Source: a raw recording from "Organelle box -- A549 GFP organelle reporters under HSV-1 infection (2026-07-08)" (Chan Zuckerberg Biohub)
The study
Live A549 human lung adenocarcinoma cells, each well carrying one GFP-tagged organelle marker, are left uninfected or infected with mCherry-tagged herpes simplex virus 1 (HSV-1) at MOI 3 and imaged on a spinning-disk confocal every 3 h.

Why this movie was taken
It is one of 32 infected fields (wells B3, C3) filmed with this marker, alongside 18 uninfected control fields (wells A3, D3); nobody chose it for what it shows. This field is from infected well C3. Top left: GFP-TOMM70, mitochondrial outer membrane, maximum projection that may not span the whole cell depth. Top right: label-free phase, one plane. Bottom left: the virus's mCherry, which fills infected cells, one plane. Bottom right: Hoechst (DNA), one plane. Seven frames, at 0, 3, 6, 9, 12, 15 and 18 h after virus was added; 0.351 µm per pixel. Cells can move, divide or detach unseen between frames. Fluorescence has gamma 0.7 and fixed contrast; the brightest parts can saturate. Bleaching, drift and focus are uncorrected.

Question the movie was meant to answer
Over 18 h after virus is added, what happens, if anything, to the viral mCherry signal, mitochondria, nuclei and cell shape, and when?

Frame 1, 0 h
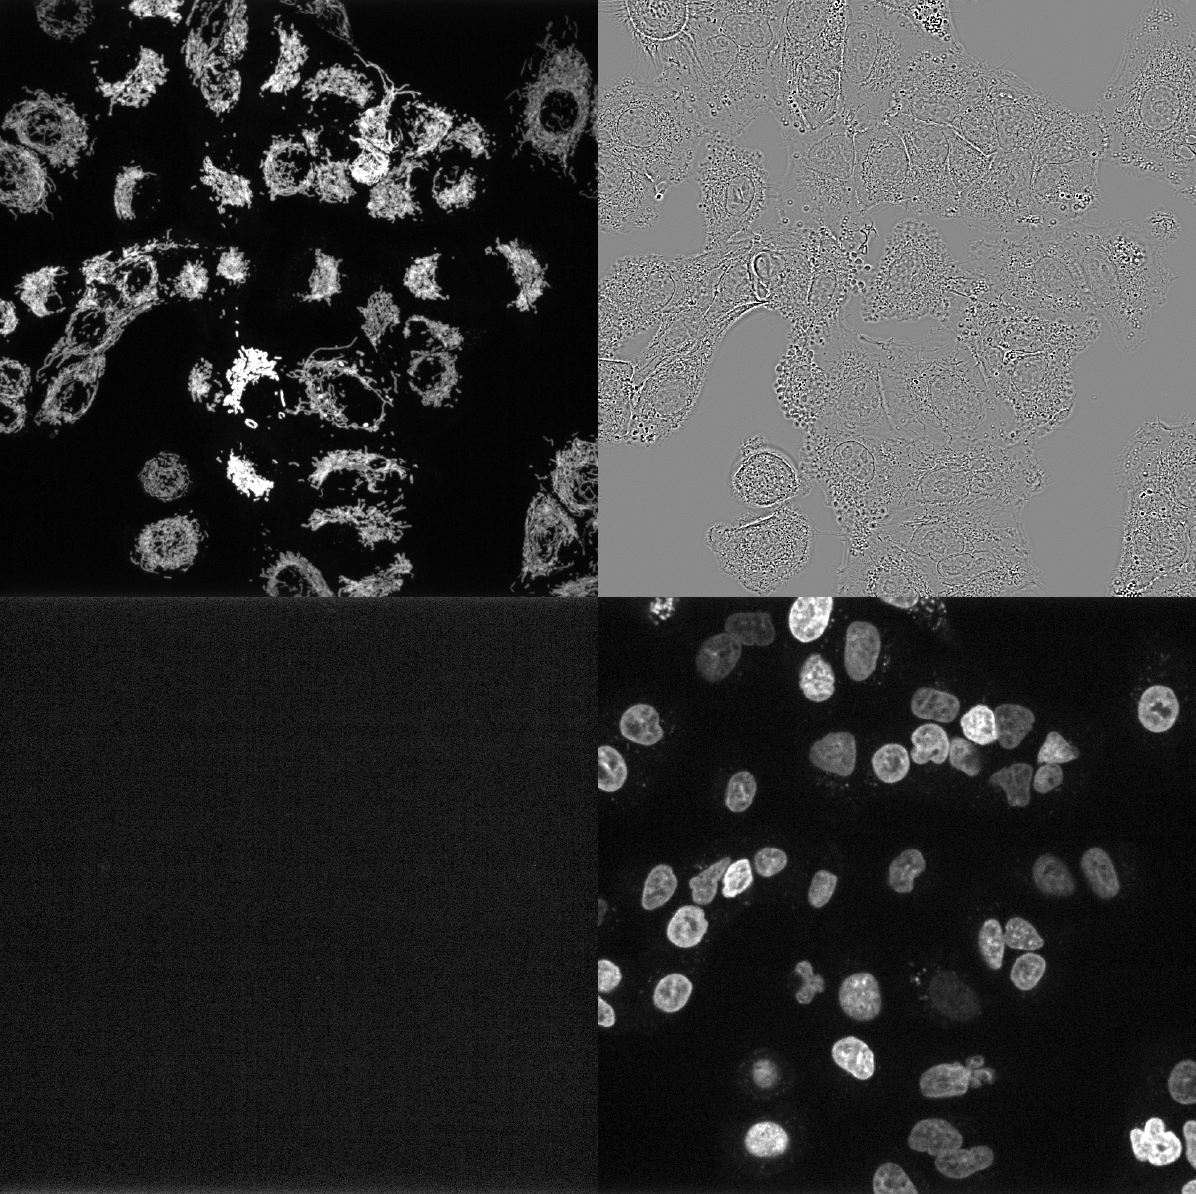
The A549 cells are at their starting point: virus has just been added and no cell yet makes detectable viral mCherry, whose panel holds only camera-level background. That does not rule out attached or entering particles. In HSV-1 infection generally, the virion fuses with a cell membrane, the capsid travels along microtubules to a nuclear pore, and the injected DNA is transcribed in the nucleus, so a reporter that fills the cell needs hours of new expression. At MOI 3, roughly 95% of cells should receive at least one infectious unit if the titre holds for these cells.

TOMM70, an import receptor on the mitochondrial outer membrane, outlines the organelles that supply ATP and host antiviral signalling. Most cells carry threads and short rods packed around the nucleus or in a crescent on one side of it; a few are much brighter, probably from uneven tag expression. Phase shows mostly flat, spread cells in islands, their nuclei largely smooth and oval with textured chromatin. Two cells at the lower left of the group are already rounded or compact, and several nuclei are lobed or fragmented. This early variation cannot be credited to viral replication, so later rounding or nuclear change must be judged against it.

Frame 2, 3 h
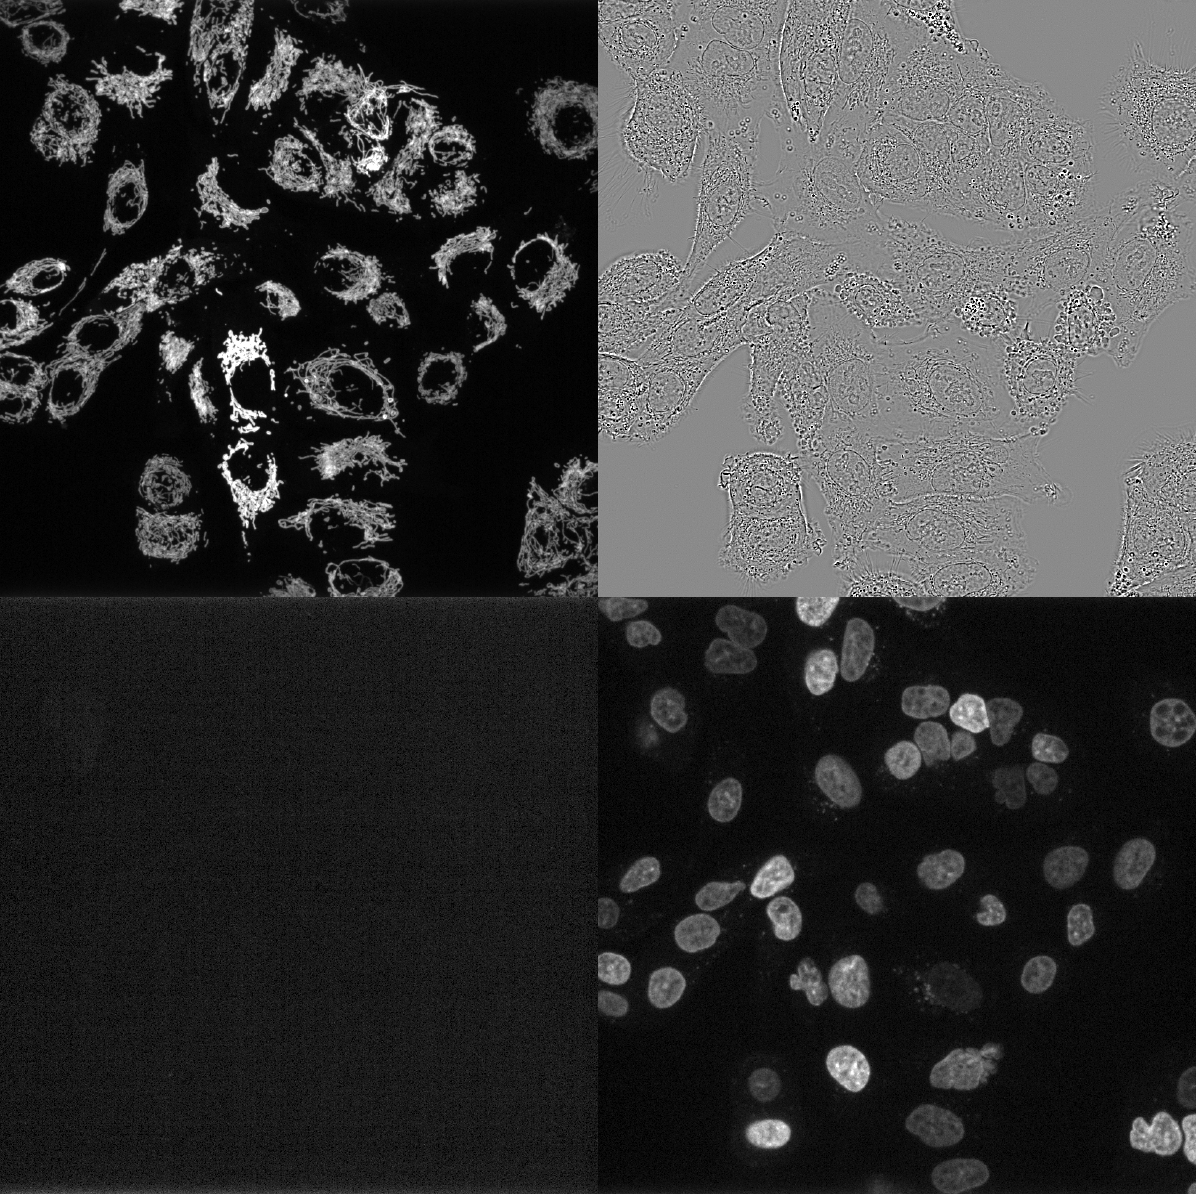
The cells are still in the silent or earliest phase of infection: viral mCherry stays at background, with at most a barely perceptible haze over one cell near the upper left. In HSV-1 infection generally, immediate-early genes are already active by about 3 h, so the lack of a clear signal says only that little reporter has accumulated, not that the viral genome is idle.

The mitochondria have rearranged. Many compact caps have loosened into longer threads that reach around the nucleus, most plainly in the two cells with the most TOMM70 signal. Uninfected fields of this experiment show no such lengthening over the same 3 h and keep their caps and short rods, so recovery from handling is an unlikely cause and an early response to the virus is more likely. Longer mitochondria have been measured in other HSV-1-infected cells, though at 8 to 12 h (PMC11045090). The rounded cell at the lower left has flattened against its neighbour, so its rounding was reversible. Meanwhile two cells right of centre have become compact and granular, without detectable mCherry. Most nuclei remain oval with textured chromatin, and show no clear sign of viral replication compartments.

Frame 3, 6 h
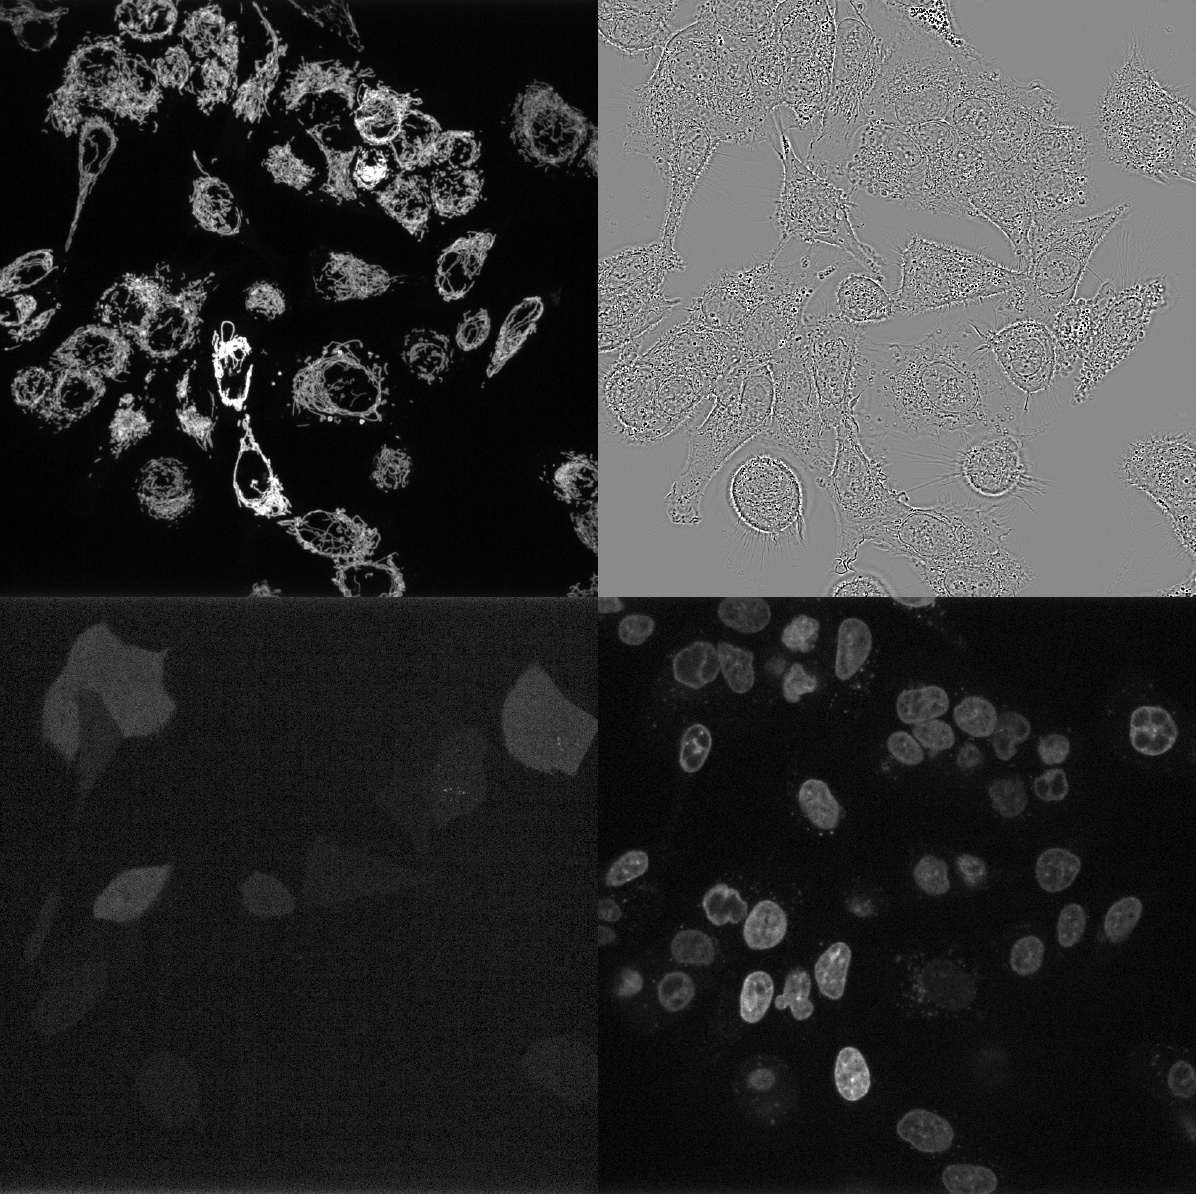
Viral gene expression has become detectable, but unevenly, and the first fusion is already apparent. mCherry fills the upper-left cells, the cell at the right edge and a spindle-shaped cell at mid-left, and is fainter in several others; the rest remain at background, probably reflecting differences in entry time, viral dose or host state. At the upper left, a hazy cell and its mitochondria-capped neighbour were separate at 3 h. They now share one mCherry level and one mitochondrial network around two nuclei, with no border between, as expected if they have fused. A dimmer cell beside them keeps a sharp step.

Nuclei are changing in some of the same cells: in several positive ones, Hoechst has withdrawn to the rim and into strands around dark areas. This fits viral replication compartments displacing host chromatin, though no viral DNA marker confirms it. The right-edge nucleus already had dark patches at 3 h, so some of this may have begun earlier or be nucleoli.

Mitochondria remain largely threadlike. The cells have begun to draw in: several have rounded, trailing retraction fibres, and the area they cover falls from about 72% to 65% of the field, whereas uninfected fields keep filling. One near the bottom shrank from a broad sheet without detectable mCherry, so rounding does not track reporter level.

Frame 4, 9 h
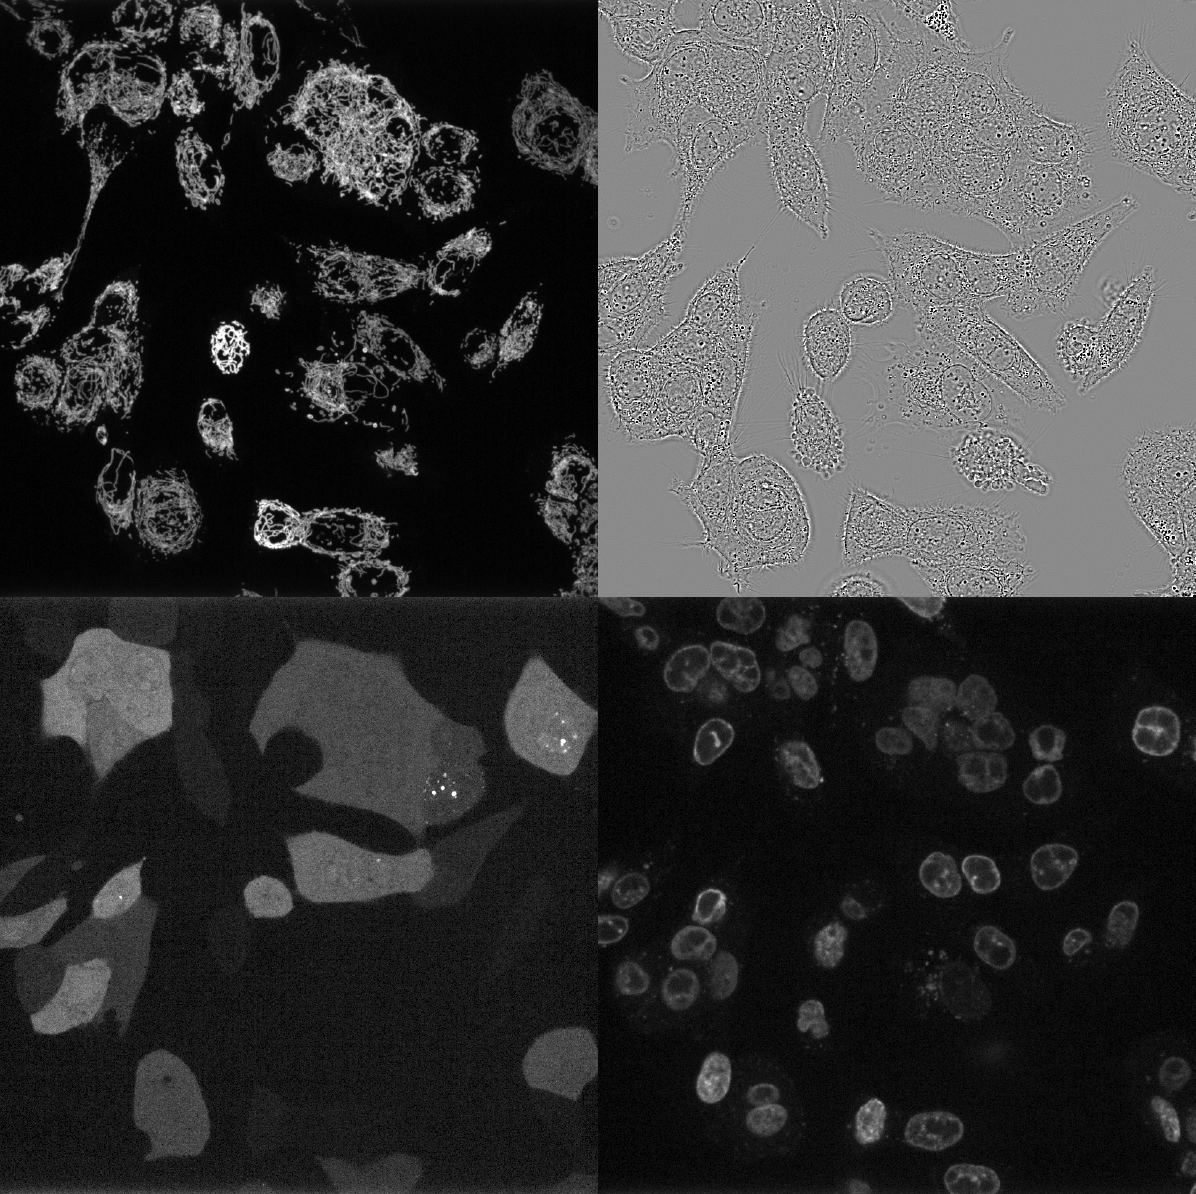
Fusion has now joined a whole group of infected cells. In the upper-centre island, several separate TOMM70 rings have given way to one network around about six nuclei. mCherry fills this area evenly, and the very bright TOMM70 cells no longer stand out, as if their contents had mixed. In other HSV-1 infections, viral gB, gD and gH/gL on the cell surface can drive such syncytia. Overlapping cells explain the evening-out less well. Most of the fused territory was at background at 6 h, while the already positive cell at the island's right margin has stayed outside with its neighbour, now dimmer than the syncytium, so fusion did not simply select the cells with most reporter.

Viral expression has strengthened in the early positives and spread to roughly three quarters of cells, though some remain near background. Hoechst-poor interiors with bright rims are now common in positive cells, consistent with growing replication compartments. mCherry puncta brighten in two places; their identity is unknown.

Mitochondria stay largely threadlike, so strong viral expression has not yet fragmented them. Cells continue to draw in and gaps between them widen. The lower-left rounded cell has respread while its mCherry rises, whereas the rounded cell near the bottom is now blebbing without detectable mCherry; blebs show a contracting cortex and could mean stress, early death or reversible rounding.

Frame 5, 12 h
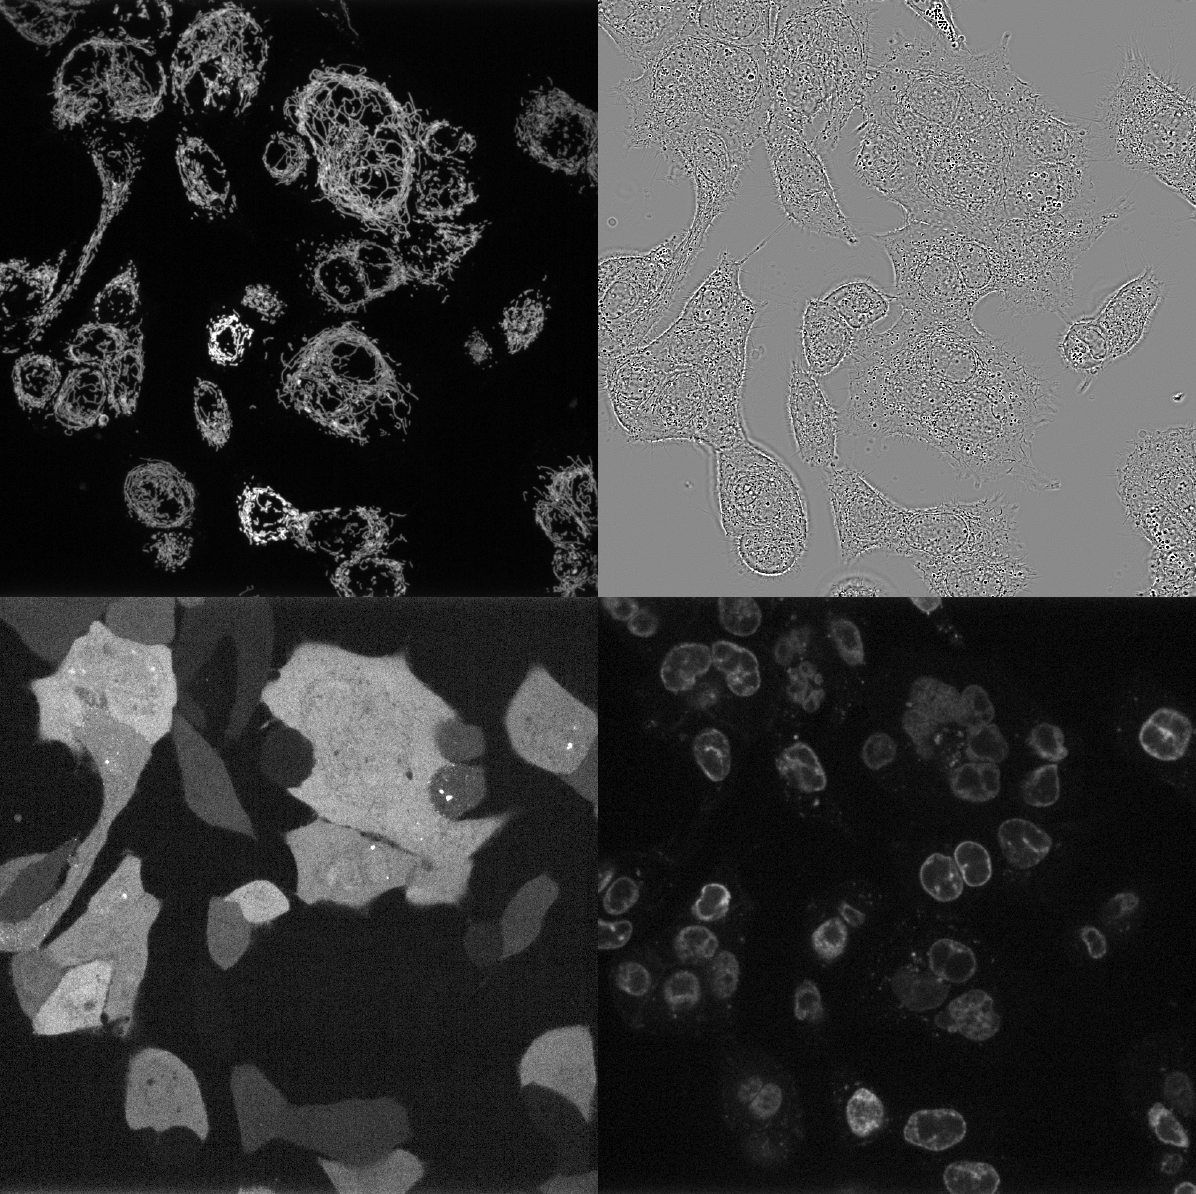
Infected cells are fusing more widely while their viral output rises. The upper-centre syncytium is much brighter, and the faint cell on its lower right has reached nearly the same mCherry level with no border between them, as expected if cytoplasm has mixed. In the centre, three cells that were separate at 9 h, a flat one, an elongated one and the rounded, blebbing one near the bottom, have been replaced by a single broad sheet. It has one outline and one mitochondrial ring around three nuclei, including a mottled one like that of the cell that rounded. They have probably fused too, although mCherry is still too low to show mixing. The blebbing cell was therefore probably not dying.

At mid-left the spindle cell and dimmer sheet have come to similar mCherry levels, but their mitochondria still form separate groups, so the match need not mean fusion. Several neighbours keep sharp mCherry steps, so fusion is selective.

Within the large syncytium, some nuclei crowd into a diffuse Hoechst mass, and long threadlike mitochondria wrap around the cluster. About nine in ten cells now make mCherry, including the bottom pair. That pair's long mitochondria have become short rods, although the brighter syncytium keeps its threads, so fragmentation does not simply follow reporter level.

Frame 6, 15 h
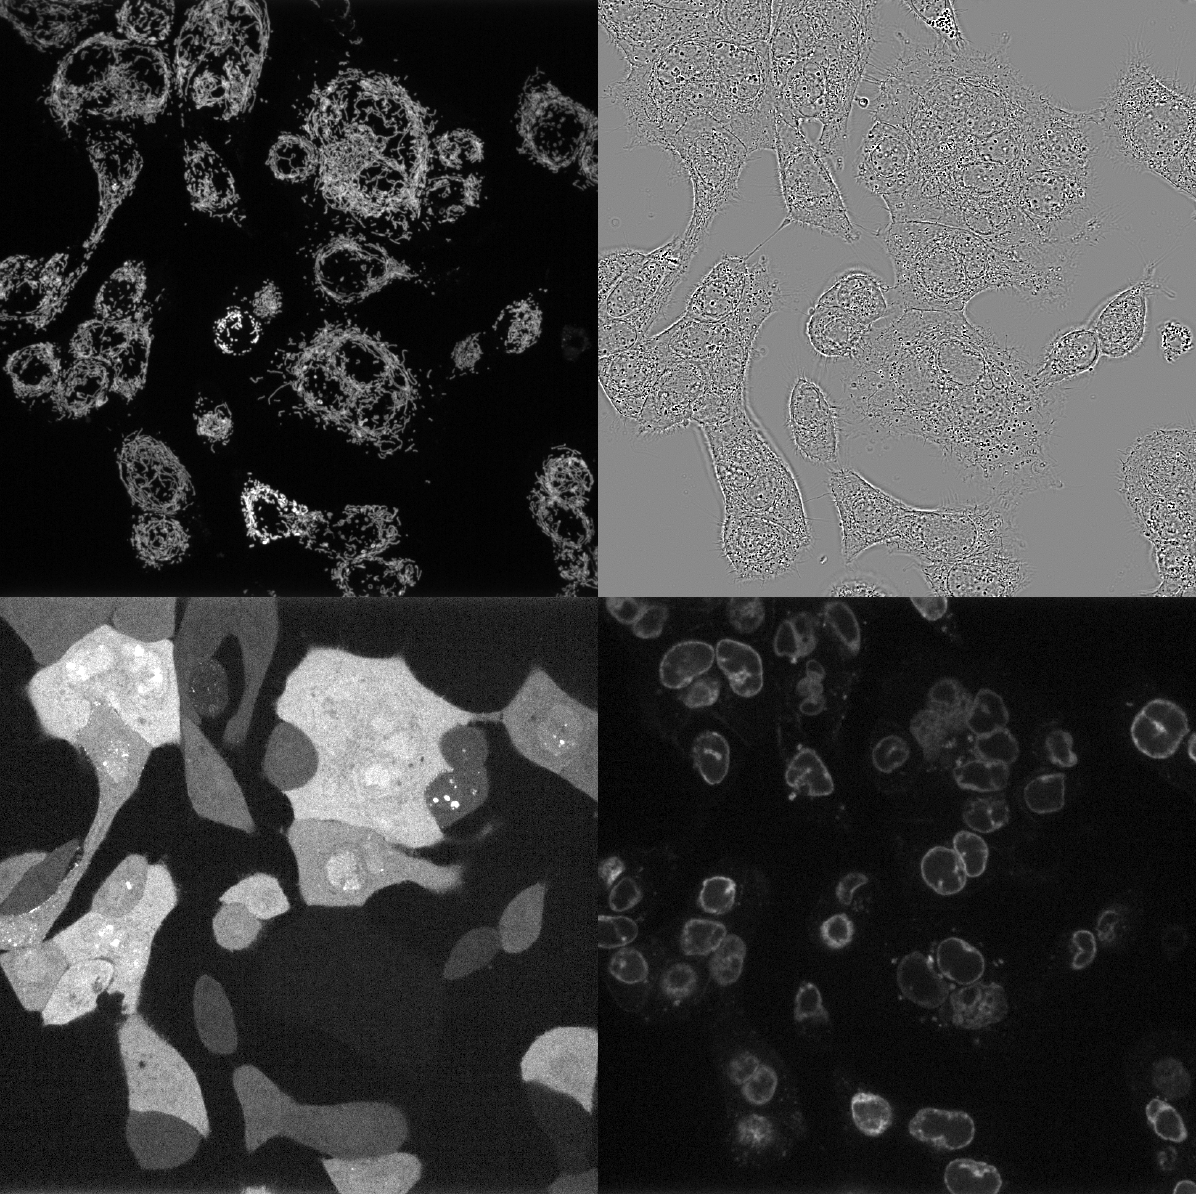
The infected cells now appear well into the productive phase: mCherry rises in most positives and also gathers in patches inside nuclei. In the cell below the large syncytium and the right-edge cell, the nucleus is about a fifth to a quarter brighter than the cytoplasm; in the upper-left cell and the syncytium mainly the patches stand out. The right-edge nucleus already held bright puncta and a mild excess at 9 h, so this is a build-up rather than a sudden shift. If mCherry is fused to a viral protein, the patches could mark replication or capsid assembly sites, but the fusion partner is not given. Several of these nuclei have enlarged since 6 h, with chromatin pressed to the rim; in other HSV-1 infections nuclei also swell by 12 to 16 h (PMC6832731).

The wide central sheet has similarly cleared nuclei with mCherry barely above background, so nuclear remodelling need not track reporter level. Late cells continue switching on, including the narrow cell near the bottom, which has also become compact.

The syncytium's lower-right lobe has retracted, and sharp mCherry steps still separate it from its neighbours. At mid-left the spindle cell stands out again, now dimmer than the sheet that has overtaken it, so those two had not mixed. Mitochondria shorten more widely: they are punctate in the two cells with most TOMM70, and the syncytium's long threads have broken into shorter ones.

